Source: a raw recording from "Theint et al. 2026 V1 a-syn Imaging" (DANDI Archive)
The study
The authors inject primary visual cortex (V1) of Thy1-jRGECO1a mice with alpha-synuclein pre-formed fibrils, which seed aggregates, or a control solution, and image the awake mice through a cranial window over the following months, as a model of early Lewy body dementia.

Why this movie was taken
It is one of many recordings of spontaneous and visually evoked activity, collected to compare injection groups over time. Here the awake, head-fixed mouse faces a black screen, 7 months after injection; the file does not say which injection it got. Two-photon imaging of upper layers of V1, one plane, depth not given. jRGECO1a is a red calcium indicator that brightens when neurons and their processes fire; aggregates are not reported. Left: fluorescence. Right: same field, rise above each pixel's 30th percentile (dF/F), black 0% to white +60%; faint flickering grain is photon noise. Pixels 1.1 µm; each panel about 410 µm wide. 150 frames, 0.4 s each (four raw 10 Hz frames averaged), 0 to 59.6 s, excerpted from a 3000-frame recording. Sideways motion was aligned; motion in depth and bleaching were not corrected. The excerpt was not chosen for its content and may be uneventful.

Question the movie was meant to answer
Without a visual stimulus, which neurons or processes are active in this field, how often, and are they active together or separately?

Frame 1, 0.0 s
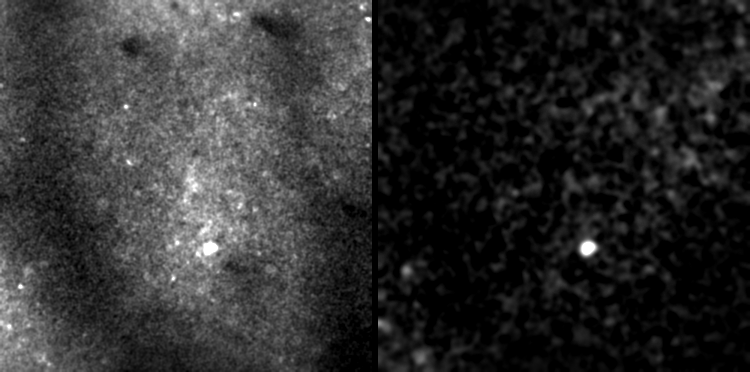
This is upper-layer visual cortex in an awake mouse. In Thy1-jRGECO1a lines the indicator is expressed mainly in glutamatergic pyramidal neurons (PMC6181368), so the diffuse fluorescence is probably neuropil: dendrites and axons too fine and crowded to resolve. The broad dark bands are probably shadows of overlying blood vessels, and signal there is harder to detect. When a neuron fires, calcium enters through voltage-gated channels and binds the indicator; the signal outlasts the spikes, so each 0.4 s frame reports recent firing, not single action potentials. With only a black screen, activity should come from recurrent cortical input and arousal or movement. The recording asks whether cells fire alone or together, which seeded alpha-synuclein might alter, though this animal's injection is unknown.

One compact structure of about 15 µm, the size of a cell body, is already active, at least 60% above its own baseline. It is probably a pyramidal neuron caught during or just after a burst whose onset preceded the excerpt. No other cell body joins it; the neuropil shows only faint, patchy elevation on the far side of the field, close to noise. Several small bright puncta do not rise in dF/F. They are probably indicator trapped in lysosomes, which is known in these lines (PMC6181368), although autofluorescent lipofuscin is also possible.

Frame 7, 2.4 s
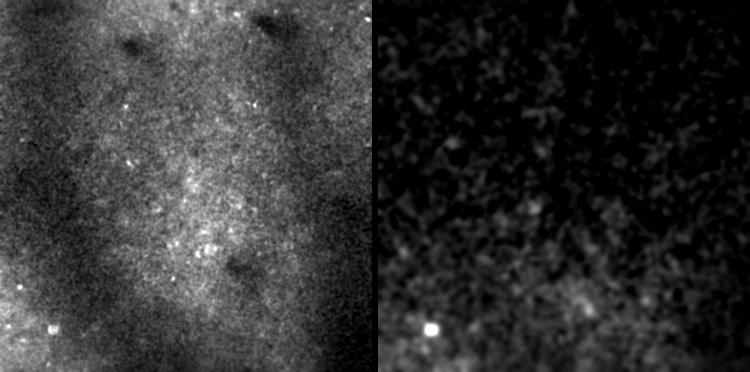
The neurons in this patch fire in a staggered way, with short overlaps, rather than as one synchronized group. The first cell falls most of the way to baseline by 0.8 s, so its burst had probably ended around the start of the excerpt as calcium was pumped out. A different cell, about 75 µm away, then rises by 1.2 s and fades over the next two frames. Its bright rim around a darker centre fits a soma whose indicator is excluded from the nucleus. Two weaker cells are active at 1.2 s as well: one near the field edge, which lasts to 1.6 s, and one about 130 µm from the ring-shaped soma. A close neighbour of the edge cell had brightened briefly at 0.4 s.

By 2.4 s yet another cell jumps to at least 60%, after a weak start one frame earlier. Surrounding neuropil is raised by about 10% on the same side of the field, possibly from shared local input, though uncorrected depth motion could also cause this. Such brief overlaps do not show coordination.

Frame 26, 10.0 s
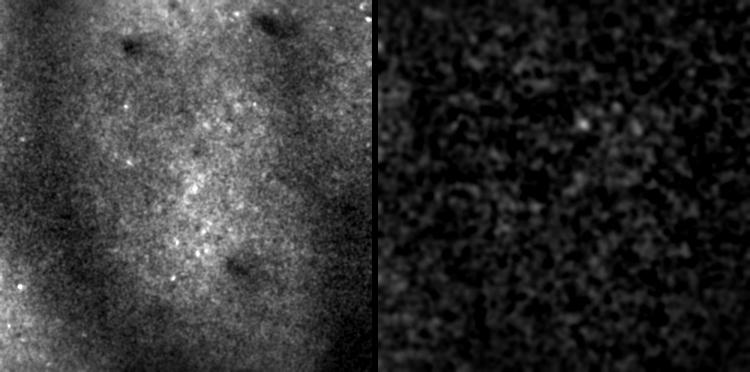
The local network stays sparsely active, with single cells bursting at different times rather than as a group. The neuron that began to rise at 2.0 s peaks at 2.8 s, is still strongly elevated at 3.6 s and is nearly clear by 4.4 s. Thy1-driven jRGECO1a has a half-decay of only about 0.11 to 0.18 s in visual cortex (PMC6181368), so a signal this long fits spiking that continued for a second or more. The neuropil around it peaks with it, has lost more than half its rise by 3.6 s and is gone at 4.0 s.

At 3.6 s a soma in the central cluster, roughly 185 µm away, is also bright, so the two overlap, but the first began earlier. The cluster is weak again at 4.8 and 6.4 s, then one cell there flashes to at least 60% at 6.8 s and is mostly gone by 7.2 s. It lies within about 4 µm of the soma that was bright at 0.0 s, so the same neuron has probably fired again. Weaker signals follow there to 8.8 s, some about 10 µm away, so an adjoining neuron may contribute.

Elsewhere, lone sources rise at 3.2, 4.4, 5.6 and 9.6 s. By 10.0 s the cluster is quiet and only one or two weak spots appear, showing no field-wide burst.

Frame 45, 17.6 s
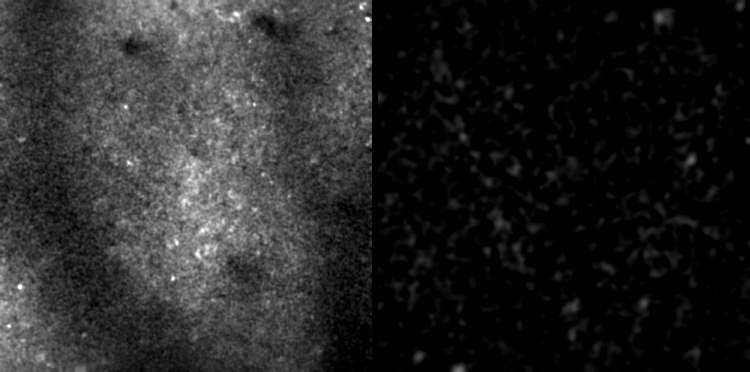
Scattered cells overlap loosely, and the network then passes through its deepest lull so far. One cell in the upper field fires first, at 10.4 s, and is still raised at 11.2 s when two others join, 115 to 275 µm apart, with neuropil slightly raised on one side of the field. All three have largely faded by 12.4 s. Common input could recruit separate cells this way, but their onsets differ and most of the field does not join. A single source near a field edge then flashes at 12.8 s and decays within two frames.

At 14.0 and 14.4 s the diffuse neuropil signal falls by about 7 and then 9%, and almost no cell stands out; it is back within one frame. The small bright puncta keep their contrast and position through the dip, which argues against smearing, a large focal shift or a dimmer laser. A brief, shared loss of synaptic and dendritic activity is therefore the likelier reading.

Weak spots follow from 14.8 to 16.8 s, some in the central cluster. A lone source near the lower edge fires at 17.2 s, and by 17.6 s the field is quiet again, though less so than at 14.4 s.

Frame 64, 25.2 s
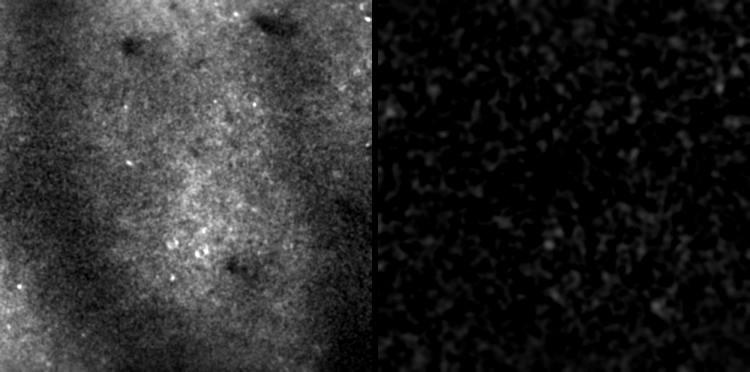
Separate neurons fire in two loose clusters of activity, and the network then falls quiet. The first begins at 18.4 s, when about eight compact sources, probably somata or thick processes, are raised in different parts of the field. At 18.8 s four stand out, 85 to 320 µm apart, two of them continuing from the frame before. All have faded by 20.0 s. Two other cells, about 100 µm apart, then rise together at 20.4 s. The second cluster builds to 22.8 and 23.2 s and includes a ring-shaped soma near a dark vascular spot. Brief shared drive, perhaps from arousal, could bring scattered cells near threshold, but chance overlap may still explain this.

Near one field edge, two neighbours about 35 µm apart show that turn-taking is not a rule. The first fires alone at 18.4 and 18.8 s. The second rises from 21.2 s, peaks at 22.4 s and is clear by 23.6 s, and the first returns alongside it at 22.0 and 22.4 s. The second cell's two-second signal fits repeated spiking.

A cell in the central cluster flashes at 24.8 s, and at 25.2 s the field is nearly silent.

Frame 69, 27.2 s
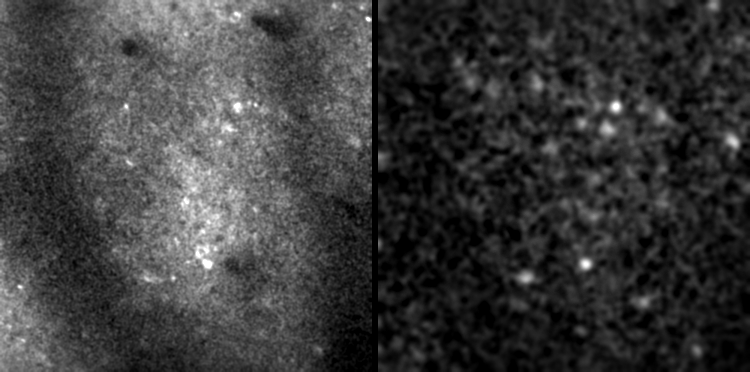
Several neurons become active together with a broad rise in neuropil, after isolated firing and a brief lull. One source near a field corner brightens at 25.6 s, then a different, probable soma near the lower edge at 26.0 s, and both are gone by the next frame. At 26.4 s the field is almost silent and the diffuse signal is about 5% lower, while the small puncta stay sharp, so this is probably a real dip in neuropil activity. The neuropil recovers at 26.8 s, and by 27.2 s it is about 7% above its usual level and about five compact sources are clearly elevated, with weaker ones among them. They include two neighbours about 25 µm apart and a cell in the central cluster roughly 175 µm away, which had also fired at 22.8 to 23.6 s. The recruitment is therefore not purely local, and raised neuropil alongside it fits shared input, possibly a brief rise in arousal.

Movement is a serious complication at 27.2 s: the normally steady puncta lose about a tenth of their contrast in that frame. Movement could shift the plane and also excite cortex, so some sources may have entered focus rather than fired.

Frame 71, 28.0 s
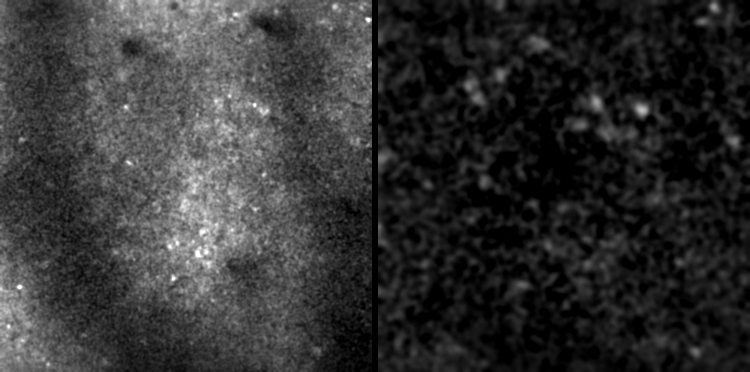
The shared rise breaks up within 0.8 s, with different cells dropping out and joining at different times rather than sustaining a common burst. The two upper neighbours that were bright at 27.2 s are gone by 27.6 s, while a source near the field edge fades gradually over both frames, which suggests some further spikes. In the central cluster, the active cell stays bright and another about 15 µm away joins at 27.6 s, which supports the idea of adjoining neurons there. Both have cleared by 28.0 s, when a source about 30 µm from the lost upper pair, weak one frame before, strengthens.

Loss within one 0.4 s frame is expected once a cell stops spiking: half-decay times of 0.11 to 0.18 s in Thy1-jRGECO1a cortex (PMC6181368) leave only about a tenth to a fifth of the signal. The cluster at 28.0 s looks much as it did before the event, and the puncta have regained their contrast. Ended firing therefore explains the losses, although some cells may have been sharpened or hidden by the movement at 27.2 s. The neuropil declines more slowly than the upper pair, over both frames.

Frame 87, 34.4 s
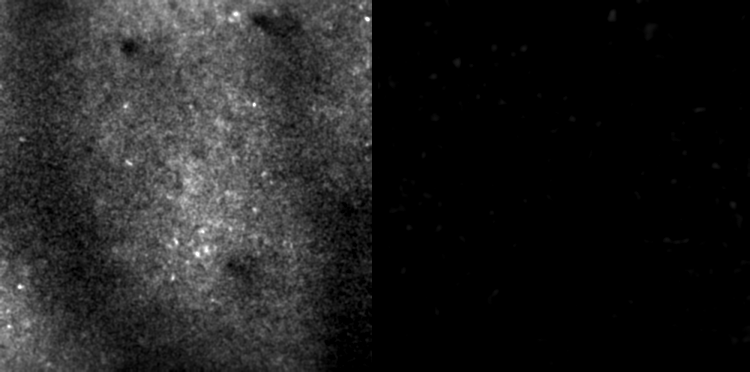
Four separate neurons overlap at 29.2 s, other groups follow, and the network passes through brief lulls. The four strong sources lie about 160 to 330 µm apart, and at least two are rounded or ring-shaped somata. They did not start together: one was bright from 28.4 s and another from 28.8 s. Neuropil stays low around them, which gives little support to a broad shared input. All four have dropped by 30.0 s, when different cells are active, including one in the central cluster. A lone soma follows at 32.4 s.

One neuron near the field edge fires repeatedly, at 29.2 s, 30.8 s and 33.2 to 34.0 s. At 33.6 s it is joined by at least three others, 200 to 415 µm apart, but none of its 29.2 s partners returns, so that group is not a repeating assembly here.

The diffuse signal dips at 30.4 s, at 31.6 s and most deeply, by about 10%, at 34.4 s. Nearly every area then sits below its baseline, which is why even the noise grain disappears from dF/F. The puncta stay sharp and in place, so smearing or a large depth shift is unlikely; a brief, field-wide fall in neuropil activity explains this better.

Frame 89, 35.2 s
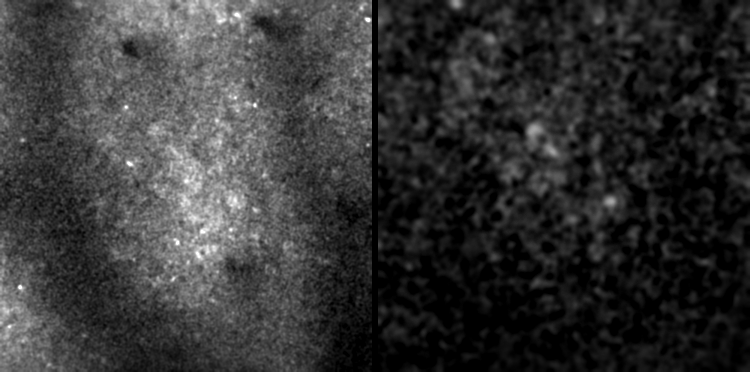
The network resumes sparse firing, with a few neurons rising above a modest, regional increase in neuropil signal. The diffuse signal climbs most of the way back by 34.8 s, a single frame after almost everything sat below baseline, and is above it by 35.2 s. Because the puncta kept their contrast and position throughout, this looks like neuropil activity returning after a short lull rather than an image coming back into focus.

A weak source near the middle of the field is already raised at 34.8 s. By 35.2 s it is brighter and a second has appeared about 30 µm away. That spacing exceeds one soma, so they are probably adjoining neurons, or a soma and a process. Another compact source, probably a soma, rises about 100 µm away, and one more appears at the field edge.

Neuropil is raised by about 5% in the upper and central field but not in the lower part, which fits shared local input or a small rise in arousal. A change in illumination would have affected the whole field.

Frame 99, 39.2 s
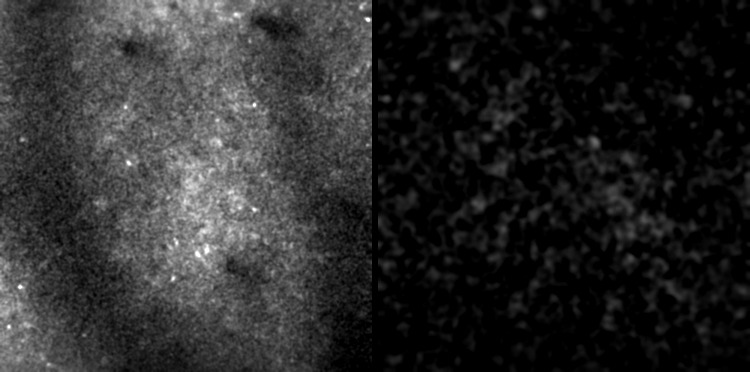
The network goes back to relay-like sparse firing, with neurons in one upper region active in ones and twos. The sources raised at 35.2 s are gone by 36.0 s, when a different one, about 45 µm from the former pair and beside a persistent bright punctum, dominates. It fades at 36.4 s and is lost by 37.2 s, as expected for a brief burst followed by calcium clearance. A source at the field edge flashes alone at 36.8 s.

Two sources about 40 µm apart then rise at 37.2 s. One, a ring-shaped soma, strengthens by 38.0 s. Its neighbour drops out at 37.6 s, just as a third appears about 70 µm away. At 38.4 s the soma has gone, the third is fading and the neighbour has returned. These neighbours therefore do not fire as a fixed group, although all are weak and a small focal shift could hide and restore one.

By 39.2 s only weak spots and faint, patchy neuropil remain.

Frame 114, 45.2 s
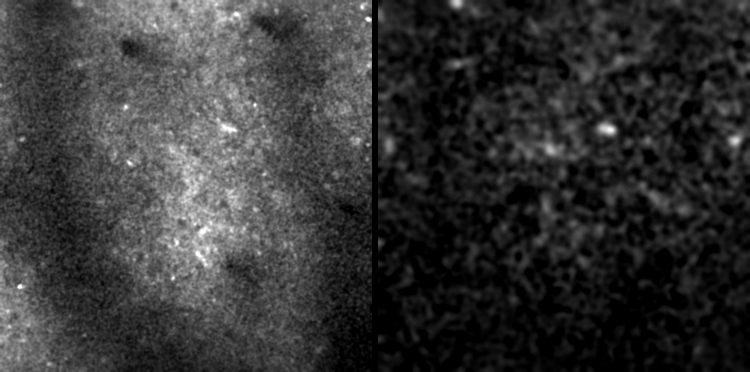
The network moves from scattered weak firing through two separate cell activations to a looser, regional rise in activity. The upper ring-shaped soma that fired at 38.0 s is weakly raised again from 40.0 to 40.8 s, and a cell about 265 µm away, near the opposite edge, joins it at 40.8 s; almost nothing remains at 41.2 s. At 42.4 s a compact source, probably a soma, is strongly elevated about 70 µm from the central cluster, with modestly raised neuropil around it and a weaker source nearby. By 43.2 s it has cleared and a cell in the cluster is bright instead; by 44.0 s that too is gone. This succession again looks like turn-taking, not a sustained joint burst.

At 45.2 s an elongated source, about 20 µm long, dominates the upper field, with a weaker one about 70 µm away and others at the field edges. It could be a soma with a proximal dendrite, or a soma smeared by movement. Neuropil is raised by about 5% in the upper and central field only, which fits shared input, perhaps from arousal. A few nearby puncta dim, so a small depth shift may contribute, but puncta across the field change little.

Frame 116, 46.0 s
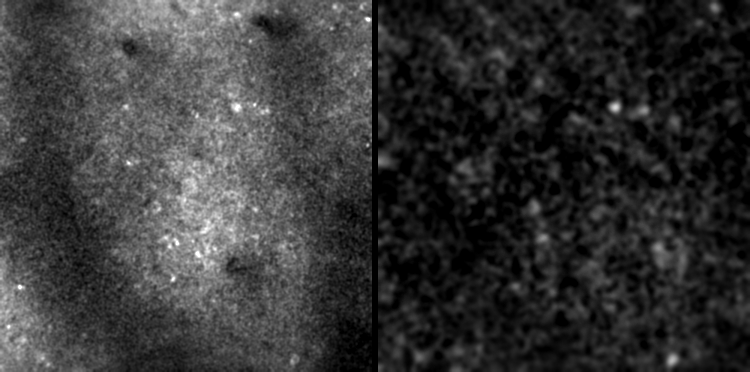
The cells of the regional rise hand over to others, while neuropil activity shifts rather than stops. The elongated upper source is much dimmer at 45.6 s and gone by 46.0 s; the source at the field edge has nearly cleared by 45.6 s. Losses at this speed fit jRGECO1a, whose half-decay in Thy1 mice is well under 0.4 s (PMC6181368), after spiking stops. The upper neuropil falls only slightly over these frames, and the lower field rises to about 6% above its usual level by 46.0 s, so overall neuropil activity is not lost.

About 25 µm from the fading source, two compact spots roughly 30 µm apart appear together at 45.6 s, and one strengthens by 46.0 s. Both lie where sources were active at 27.2 to 28.0 s, so they are probably small somata or processes firing again. Persistent puncta beside them stay visible while the spots brighten, which favours firing over simple refocusing, though a small depth shift is not excluded.

A cluster spot rises only at 45.6 s. By 46.0 s another source is active at the lower field edge, and a faint patch about 35 µm across, too wide for one soma and probably neuropil, is raised beyond the vascular spot.

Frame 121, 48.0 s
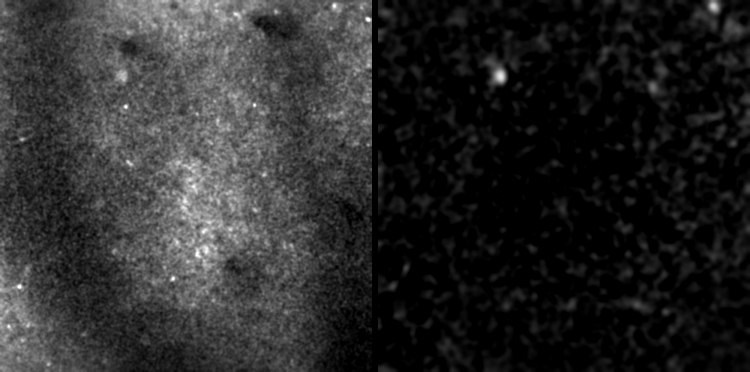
The network returns to sparse, staggered firing, ending with one clearly active neuron against a nearly silent background. A probable soma at the lower field edge stays raised from 46.0 to 46.8 s and is gone by 47.2 s, which fits a short burst followed by calcium clearance. The stronger of the upper pair, by contrast, disappears within one frame while its partner lingers. Ended spiking is enough to explain this, but the steady puncta also lose contrast from 46.4 to 47.6 s, by almost a fifth at 46.8 s, so movement or defocus probably hides some activity here.

A weak source in the upper field appears at 47.2 s and persists at 47.6 s, when a soma about 65 µm away, beside a vascular spot, also rises. By 48.0 s the first has gone and this soma is stronger, suggesting further spikes. It brightens while the surrounding neuropil falls, so it probably fired without strong shared local drive. A source about 250 µm away, at the field edge, also strengthens.

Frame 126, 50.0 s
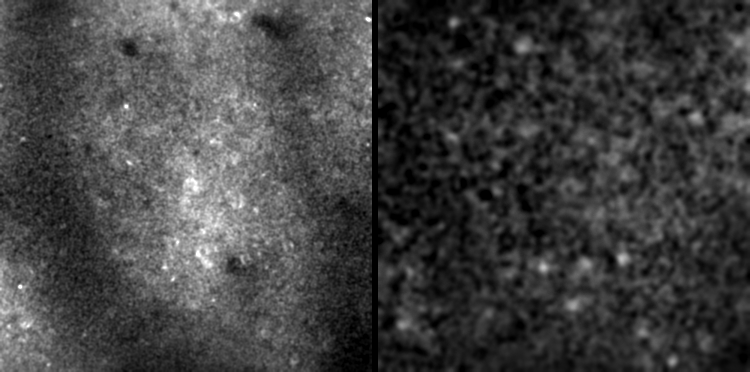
The network passes through a lull, broken by two neighbouring neurons, into the most widespread rise in neuropil signal so far. At 48.4 and 48.8 s the diffuse signal is about 6% below its usual level while the puncta are close to their normal contrast, so neuropil activity has probably dropped. The soma beside the upper vascular spot fades to a third at 48.4 s, as expected when spiking stops.

Near the lower field edge, the neuron that fired at 26.0 s appears at 48.4 s, strengthens at 48.8 s and is gone by 49.2 s. Another, about 45 µm away, is then raised through 50.0 s, so here neighbours do take turns.

Neuropil starts to recover at 49.2 s and jumps across nearly the entire field at 50.0 s, to about 9% above its usual level, when several compact sources stand out. One in the central cluster was already raised at 49.6 s. Widespread synaptic input, perhaps linked to arousal, is a likely cause: neuropil modulation in mouse V1 is known to be coherent over at least 200 µm (PMC5519560). The puncta lose only a few per cent of their contrast, but the vascular spot near the cluster changes outline, so a small depth shift may add to the jump.

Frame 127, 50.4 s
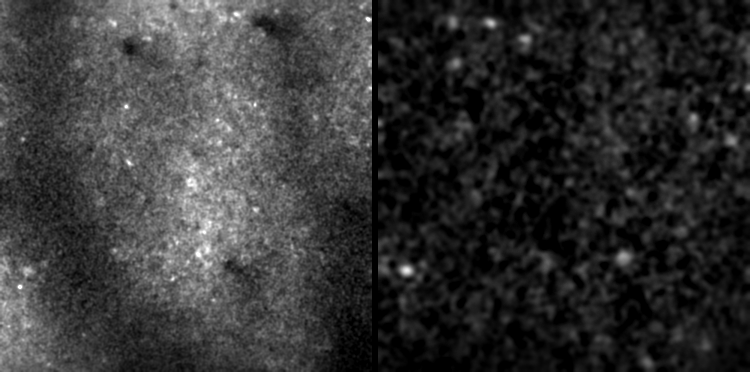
The widespread neuropil rise loses more than half its height within one frame, leaving a few separate cells active. Such a fall is within the reach of jRGECO1a, with half-decay times of 0.11 to 0.18 s in Thy1 lines (PMC6181368), so the input could simply have ended. The neuropil is still about 3% above its usual level. The bright structures of the central cluster keep much the same arrangement, although the vascular spot nearby changes outline, so a small plane shift remains possible.

One source beside that vascular spot, which appeared with the rise at 50.0 s, remains elevated as its surroundings fall, which fits its own spiking. Its neighbours about 40 to 90 µm away are lost or nearly so. A probable soma near a field edge, the one that fired repeatedly around 29 to 34 s, newly rises to about 50%, becoming visible in the fluorescence too, with little raised neuropil around it. Roughly 290 µm away, a smaller source also appears, about 40 µm from one that was already active. These two could be firing together, but a single coincidence does not show coordination.

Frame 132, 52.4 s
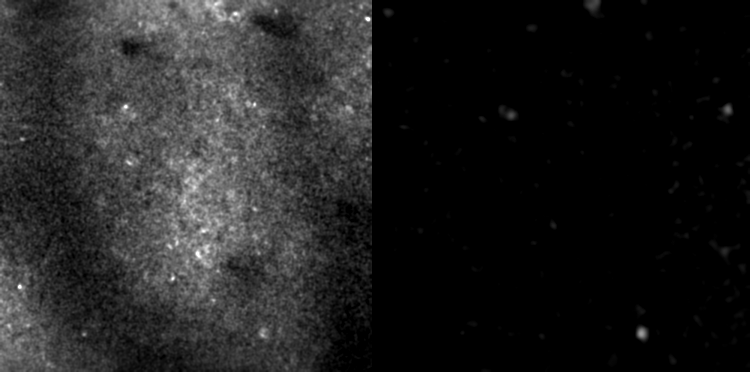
One neuron near the lower field edge fires for longer than most here, while other cells join only briefly. This is the probable soma that also fired at 48.4 to 48.8 s. It appears at 50.8 s, strengthens to a peak at 51.6 s, dims at 52.0 s and is clear again at 52.4 s. The rise over three frames fits repeated spikes adding calcium, and the dip fits a short pause between two bursts, since the indicator decays well within a frame or two.

The bright soma near the opposite edge fades at 50.8 s and is gone by 51.2 s, as expected for clearance. A cluster source at 50.8 s and an upper one at 51.2 s are each bright for a single frame, long enough for a brief burst. About 235 µm from the persistent neuron, one source rises at 51.6 s and weakens as its neighbour 35 µm away appears at 52.0 s; by 52.4 s only the neighbour remains. This is the pair that overlapped at 22.0 s, so its order is not fixed.

At 52.4 s the diffuse signal drops by about 10% across the field, as at 34.4 s, while puncta stay sharp and the lower neuron keeps its signal. That points to a brief lull in neuropil activity rather than movement.

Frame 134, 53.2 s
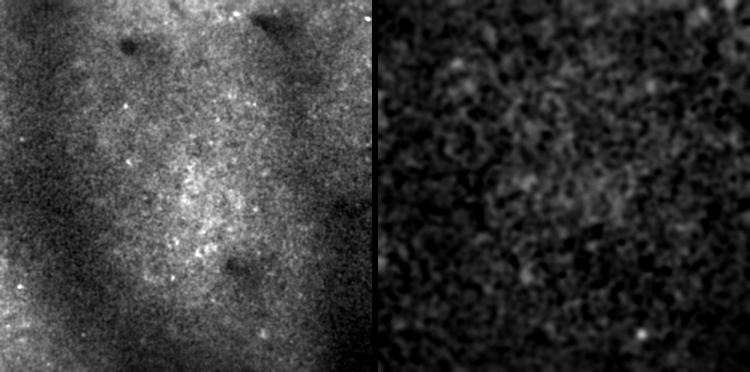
The neuropil recovers over two frames and overshoots while one neuron stays active, and few other cells clearly join. The probable soma near the lower field edge holds an almost constant signal from 52.4 to 53.2 s. Apart from the dip at 52.0 s, its activity has now lasted about 2.4 s, which needs repeated spiking because this indicator decays in a fraction of a second. Over the same frames the neuropil climbs from about 10% below its usual level to 5% above, so this cell and the neuropil are not in step.

The upper source and the one at the field edge seen at 52.4 s are lost by 52.8 s. At 53.2 s, faint neuropil covers almost the whole field, slightly stronger in the centre, with only weak compact spots. The puncta keep normal contrast throughout, and the paired bright structures in the central cluster, visible in most frames, hardly change. Refocusing therefore explains little of the recovery; a return of shared synaptic input, perhaps with arousal, is more likely.

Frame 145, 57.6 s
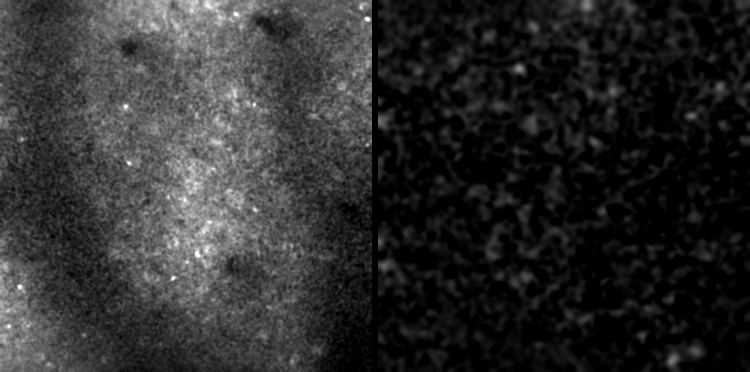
Neuropil activity stays high for several seconds while two neurons fire repeatedly and out of step. The diffuse signal peaks across the field at 53.6 s, about 8% above its usual level, declines gradually to 56.0 s and peaks again at 56.4 s. The puncta keep their contrast at both peaks, so shared input is more likely than refocusing.

A small source in the upper field, probably a soma, rises at 53.2 s, peaks with the neuropil at 53.6 s, fades to 55.2 s and recovers at 56.0 s, which fits two bursts. Two other sources are also bright at 53.6 s. The neuron near the lower field edge, about 360 µm from the upper one, is still raised at 54.0 s and lost by 54.8 s. It fires again at 55.6 s, then most strongly from 56.4 to 57.2 s, at least 60%, far above the neuropil around it, so this is its own burst.

In the centre, two sources about 75 µm apart rise together at 54.8 s; only one remains at 55.2 s. By 57.6 s the lower neuron has fallen to a low level, a normal rate for this indicator, a weaker source about 45 µm away is raised, and neuropil is back near baseline.

